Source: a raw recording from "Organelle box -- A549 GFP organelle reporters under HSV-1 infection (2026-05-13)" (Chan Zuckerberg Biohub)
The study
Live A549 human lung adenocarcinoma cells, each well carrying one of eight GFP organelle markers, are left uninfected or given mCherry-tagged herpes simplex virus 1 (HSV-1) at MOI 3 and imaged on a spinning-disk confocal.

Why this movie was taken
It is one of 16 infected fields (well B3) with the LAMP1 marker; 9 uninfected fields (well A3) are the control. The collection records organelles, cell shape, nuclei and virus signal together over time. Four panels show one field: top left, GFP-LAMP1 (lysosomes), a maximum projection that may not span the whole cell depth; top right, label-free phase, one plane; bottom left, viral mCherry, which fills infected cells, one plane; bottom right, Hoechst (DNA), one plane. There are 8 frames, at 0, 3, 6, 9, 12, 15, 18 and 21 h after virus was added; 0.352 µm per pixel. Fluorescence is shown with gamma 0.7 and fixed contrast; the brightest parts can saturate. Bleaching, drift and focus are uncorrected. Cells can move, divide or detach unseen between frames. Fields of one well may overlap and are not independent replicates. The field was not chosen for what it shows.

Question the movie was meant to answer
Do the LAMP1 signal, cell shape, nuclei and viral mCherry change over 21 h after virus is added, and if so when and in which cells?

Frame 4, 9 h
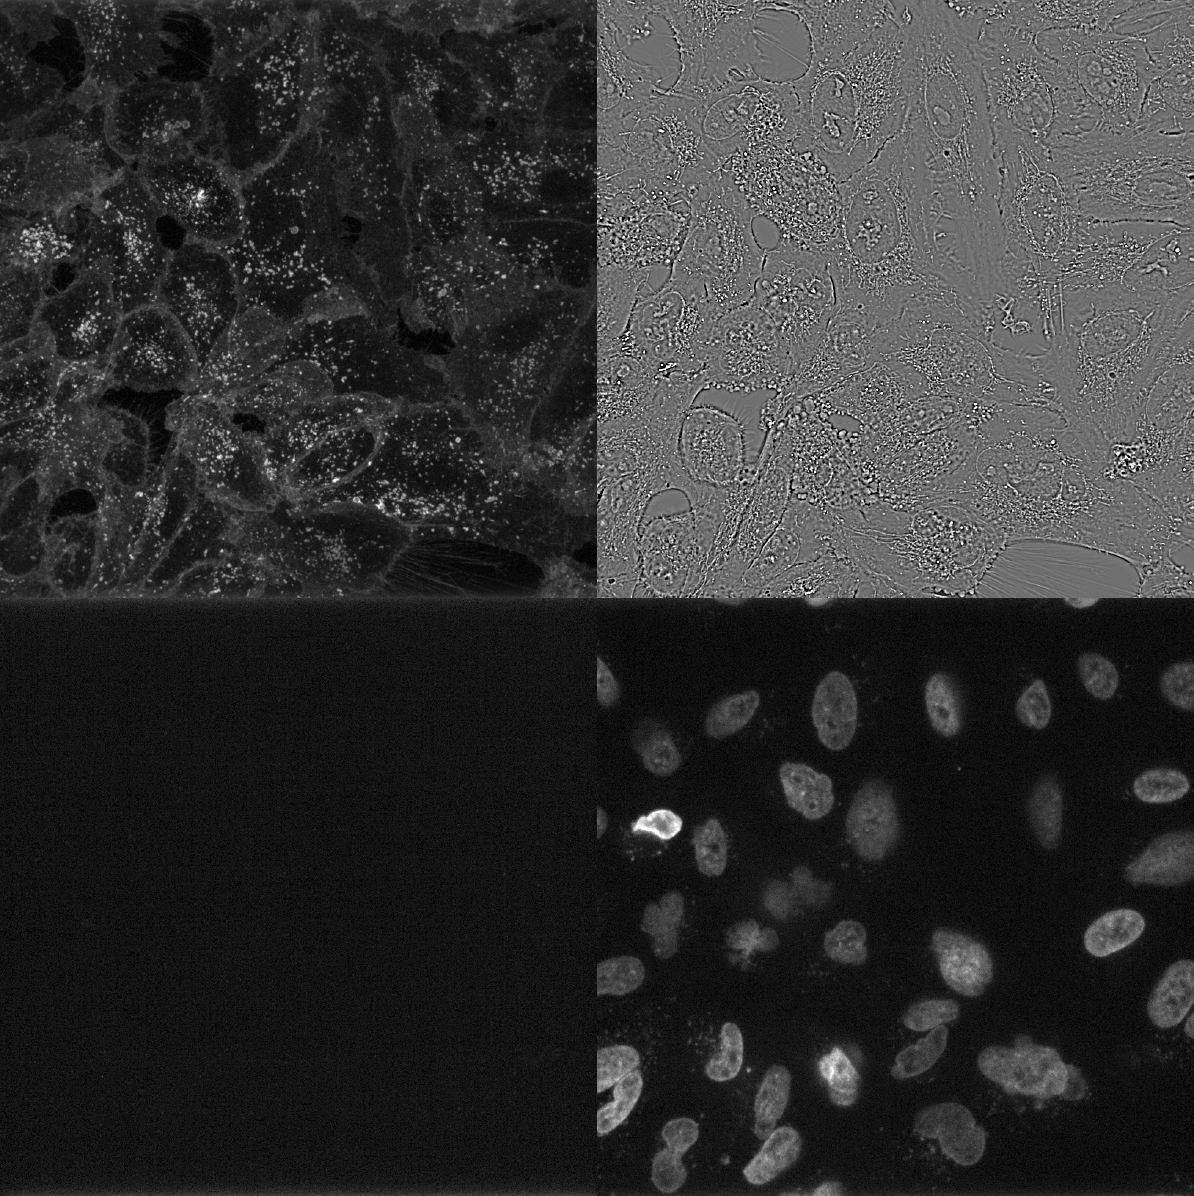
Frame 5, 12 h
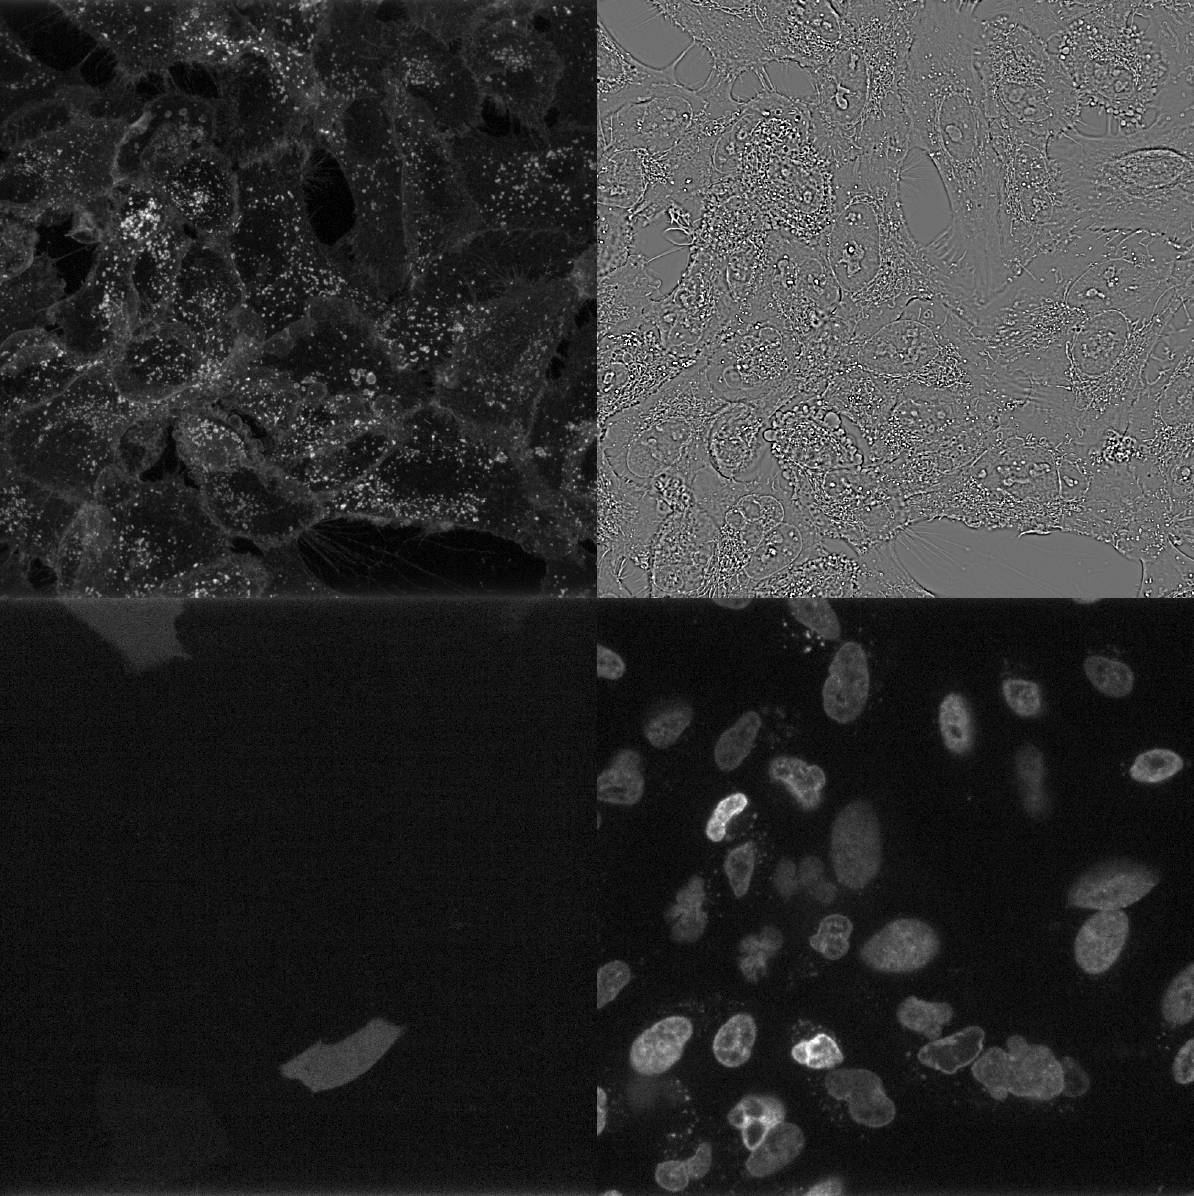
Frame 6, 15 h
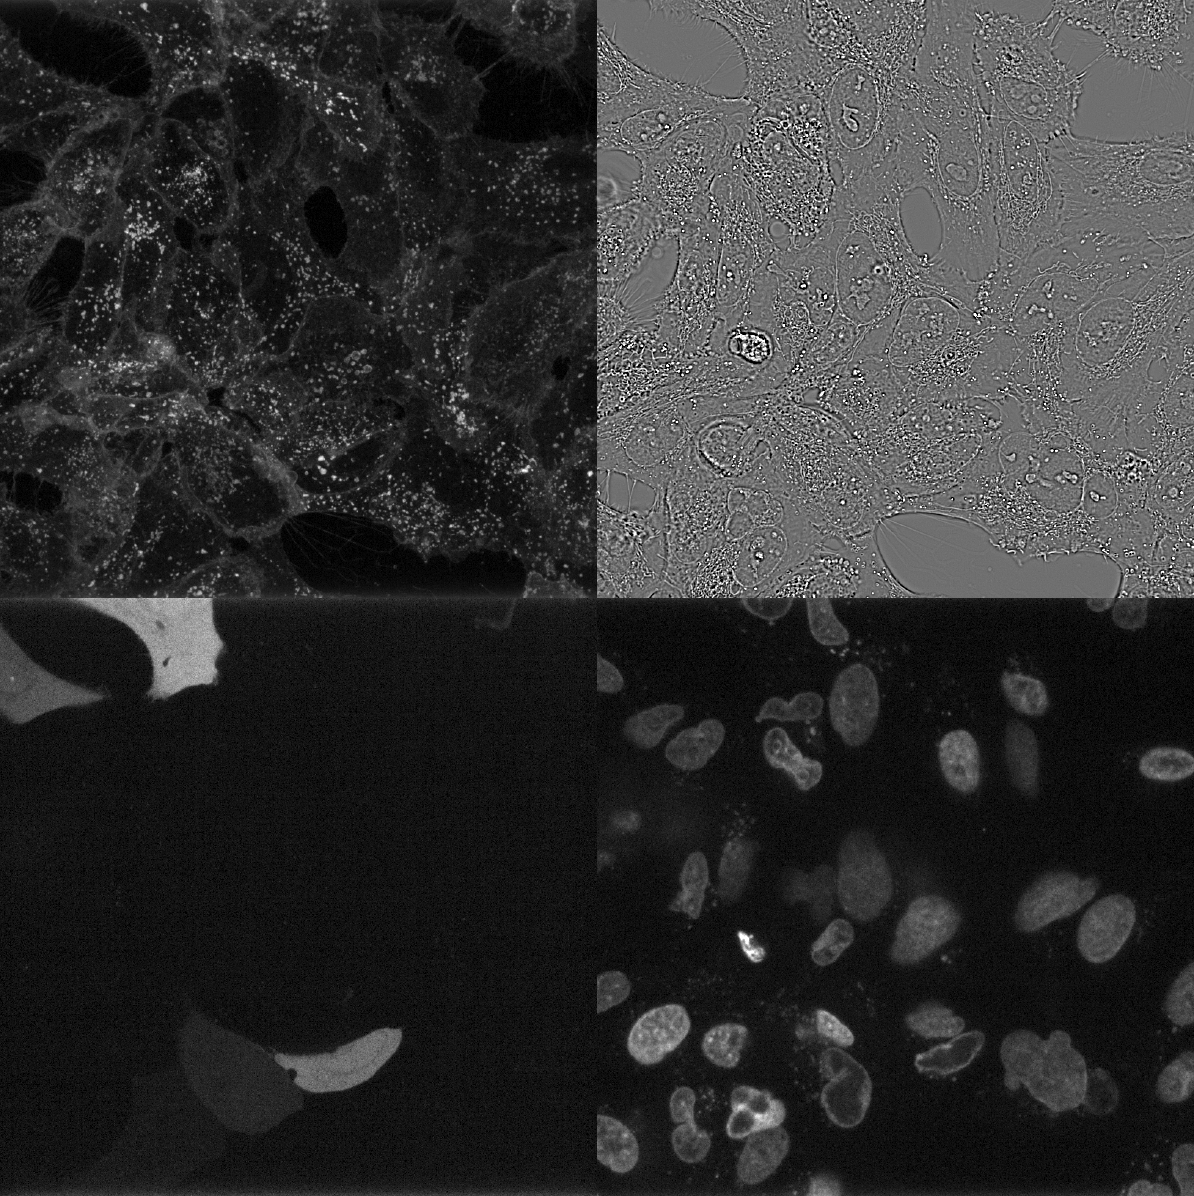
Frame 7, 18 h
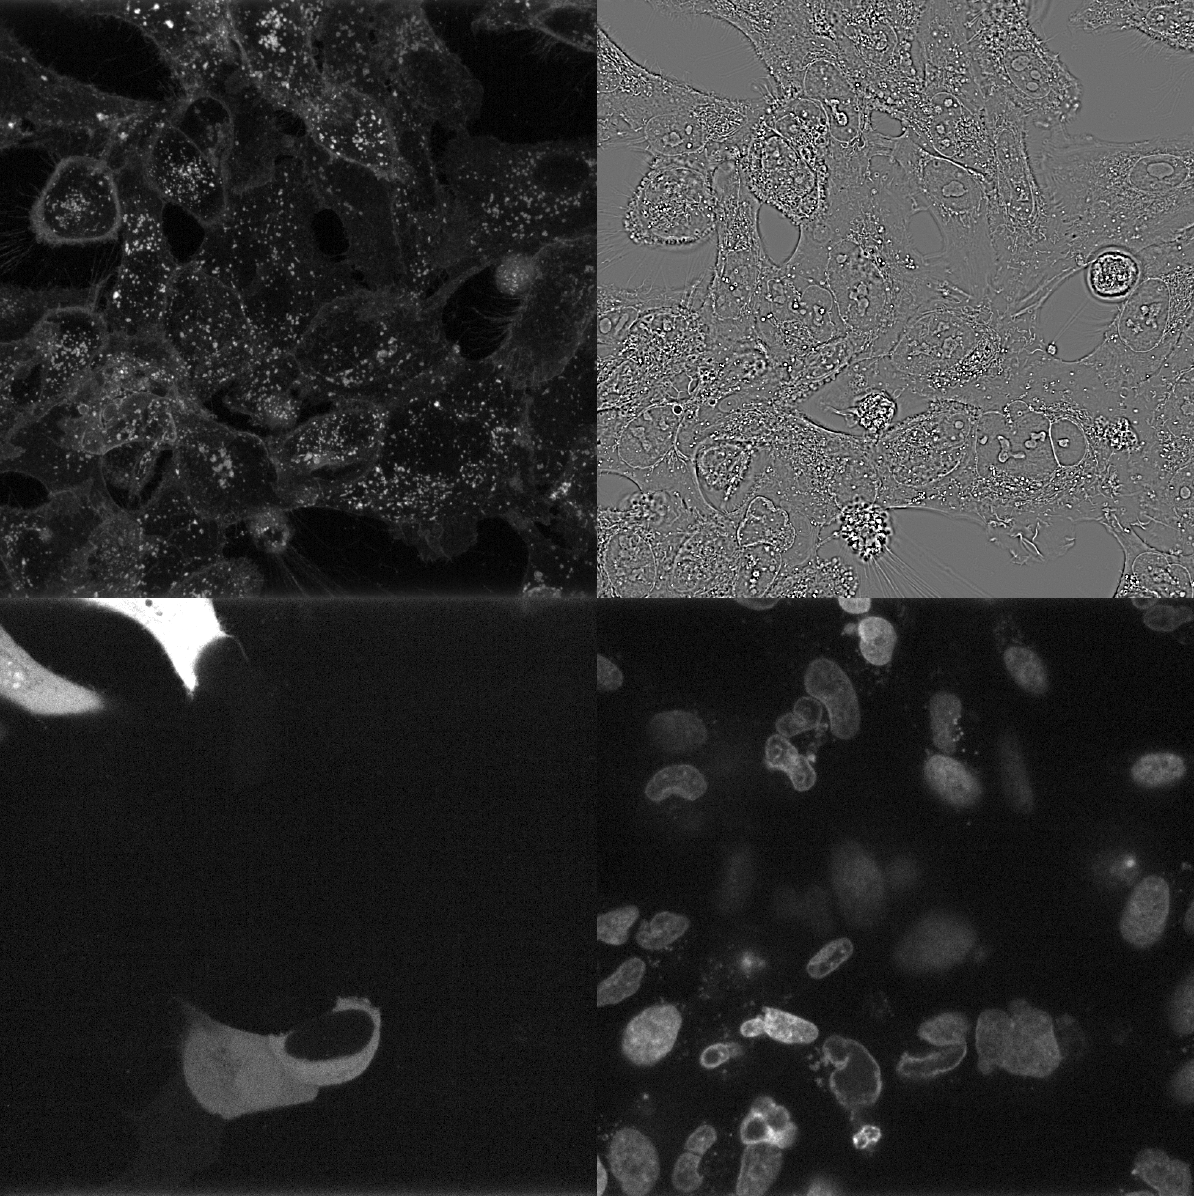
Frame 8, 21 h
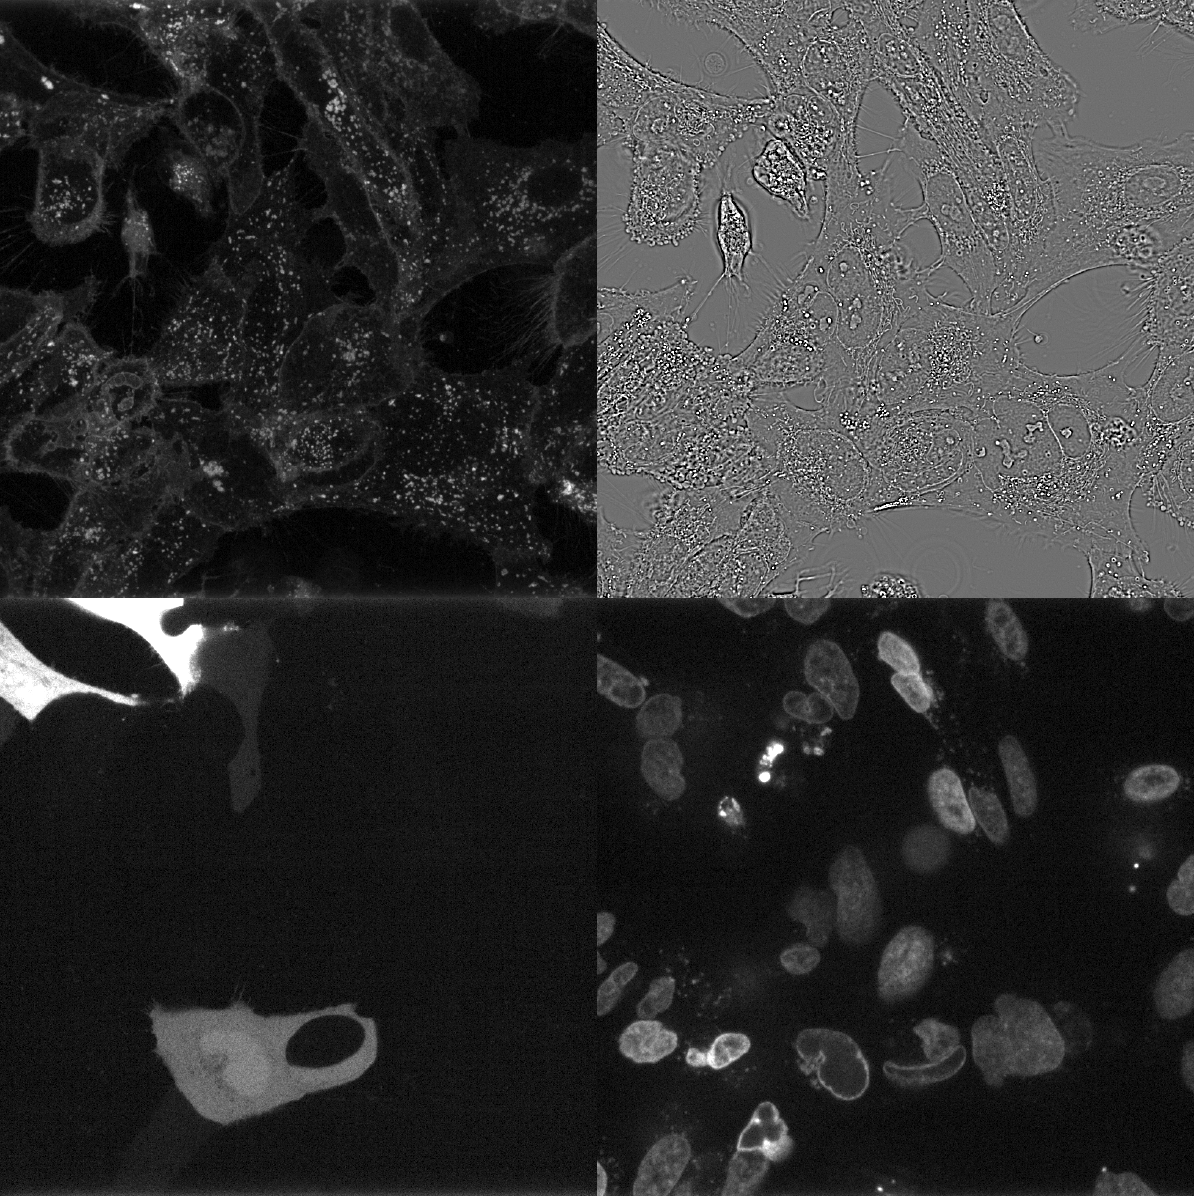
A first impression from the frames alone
Two touching infected cells go from a sharp mCherry step to equal levels, suggesting cell fusion. Seen: the gap-side cell is positive alone at 12 h. At 15 h its touching neighbour is much dimmer, with a clear border between them. At 18 h the two are similar, and at 21 h they form one evenly labelled body with no step, while the brighter cell does not rise further and may dip slightly at 18 h. Known: HSV-1 glycoproteins can fuse cells, but most wild-type strains do so weakly. Inference: a donor that stops rising while its partner catches up is what cytoplasmic mixing predicts. Independent convergence to the same expression level is also possible, and the neighbour's gain may be too large for mixing alone.

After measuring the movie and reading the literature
Touching herpes-infected cells even out; fusion unproven
Two touching herpes-infected lung cells that began with very different amounts of a viral red marker had nearly the same amount by 21 hours with no visible step between them, but we cannot tell whether they merged or each made its own marker.

The test that would show fusion, exchange of contents or loss of the membrane in 3D, cannot be run on these files, and the one border test available came out against it for this pair. What remains is a real observation with an open cause.

Herpes simplex virus can fuse cells, though clinical isolates rarely do. Here, a gap-side infected cell reads 316 in mCherry at 12 h while its touching neighbour is negative. At 15 h they read about 735 and 96-122 across a sharp border. At 18 h they read about 760 and 500-525 with an edge still visible. At 21 h they read 764 and 705, with no step in the bridge between them. Neither cell saturates.

Among 6 touching pairs with a clear step that I could follow over at least two frames in four infected fields of one well, only this one lost its step. That makes it unusual, and is the best argument for fusion. But in 3 of the 5 others the dim cell was also catching up, with ratios falling from 6-8 to about 4 while the border stayed. Steep rises and long plateaus are ordinary in these fields. So convergence without fusion is a live explanation.

The signal budget does not settle it. The brighter cell keeps its level, but its in-plane sum falls from 3.0e6 to 1.3-2.6e6 by 18 h, depending on where the cells are divided; this would cover only 13-40% of the neighbour's gain. Most of the 15-18 h rise is therefore synthesis under any reading. A LAMP1-rich band persists between the cells at 21 h. In field B_3_3, where an infected cell seems to join negative cytoplasm so that three nuclei share one outline, the comparable band faded from 34-37 to 20-22 grey. That event is the better fusion candidate, though identity between frames is inferred.

Imaging limits matter. mCherry is a single plane, so a sloping or tightly apposed border could be missed; GFP is a projection, so the LAMP1 band could come from another depth; and 3 h gaps hide the moment of change. The gap-side cell also surrounds a negative, nucleated cell in this plane from 18 h, which may add LAMP1 signal and was not tested further.

I give independent convergence 45%, late fusion plus synthesis 40%, a hidden border 12%. No paper accompanies the record and no strain is named. The nearest opened paper describes an isolate with limited fusion in fixed Vero cells; varied onset of viral mCherry is also published. At best this is one new case of a known kind. Photobleaching one partner, or imaging every few minutes with a membrane dye, would decide it.

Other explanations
1. Independent convergence, about 45%. For: the left rise (111, 548, 741) is ordinary: an isolated cell in B_3_13 goes 68 to 533 in 3 h, a cell in B_3_3 116 to 1052. Plateaus are ordinary: 314-342 over 12-21 h in B_3_3, 396-455 in B_3_13 (both of these cells touch a dimmer cell but keep their step). By 18 h the levels were within about 1.5x with an edge still visible. Ratio shrinks in 3 of 5 pairs that keep a step. Against: none of those 5 reached equality; landing within 8% needs coincidence.
2. Border hidden by overlap or close apposition, about 12%, compatible with rival 1. For: mCherry is one plane, the 18 h edge is softer, apposed membranes are below resolution. Not testable without mCherry depth.
3. Already connected or sister cells, about 3%. Against: 316 against 1 at 12 h.
4. Saturation, bleaching, display or background: excluded as sole cause (unsaturated pair, steady background, sharp steps elsewhere in the same frames).

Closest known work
Nearest: PMC10675736 (opened, passages). Two HSV-1 isolates differ in syncytium formation; HN19 gave 'only a small portion of membrane fusion'. Same: limited fusion without a strongly syncytial phenotype. Differs: fixed Vero cells with ZO-1 staining, no live intensity.
PMC13556964 (opened, passages): review; clinical isolates rarely form syncytia, mutants do, wild type does with salubrinal. PMC5962101 (opened, only the abstract passage returned): PTP1B and HSV-1 spread and fusion.
PMC5671993 (opened, passages): live single-cell curves of virus-encoded mCherry-NLS, onset differing by more than 3 h; supports independent rise. Differs: Vero, no touching pairs in the passages read. PMC6570482 and PMC5676043 (opened, passages): cell-to-cell variation in HSV-1 expression. PMC6249643 (opened, passages): label-free HSV-1 cytopathic effect.
PMC10907354 (not opened; search abstract): entosis review, crescent-shaped outer nucleus. PMC10901367 (not opened; search abstract): heterogeneous HSV-1 kinetics in droplets. The first draft of this report confused these two ids; this is the correction.
Left as new if fusion were proved: only the live course of one pair in A549 cells, not the phenomenon.

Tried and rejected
Mass balance as proof: rejected; total nearly triples, and the donor's sum at 18 h varies twofold with the dividing line. The draft's statement that the donor never loses signal was too strong and is withdrawn: level holds, in-plane sum falls.
LAMP1 border as decisive: not decisive; in pairs with a sure mCherry step it is clear in B_3_3 and weak in B_3_13, and GFP is a projection that can add membrane from other depths, including the wrapped cell's.
Nuclear/cytoplasmic mCherry ratio: about 1.3 left, 0.95 right at 21 h; not diagnostic because the right nucleus is a thin crescent.
Multinucleation alone: rejected; apposed nuclei occur in the uninfected field and in B_3_10 before clear mCherry, and a B_3_3 cell looks binucleate at 12 h.
B_3_3 small cell (465) beside a bright cell, then a bright nucleated spike (1880) and a negative cell: identity lost, not counted.
Pairs not counted: those seen in one frame only, or below 2-fold, or saturated.
Field overlap: Hoechst cross-correlation between the four infected fields is 0.12-0.20, but this had no positive control, so small overlap is not excluded.
The wrapped negative cell: not tested in depth.

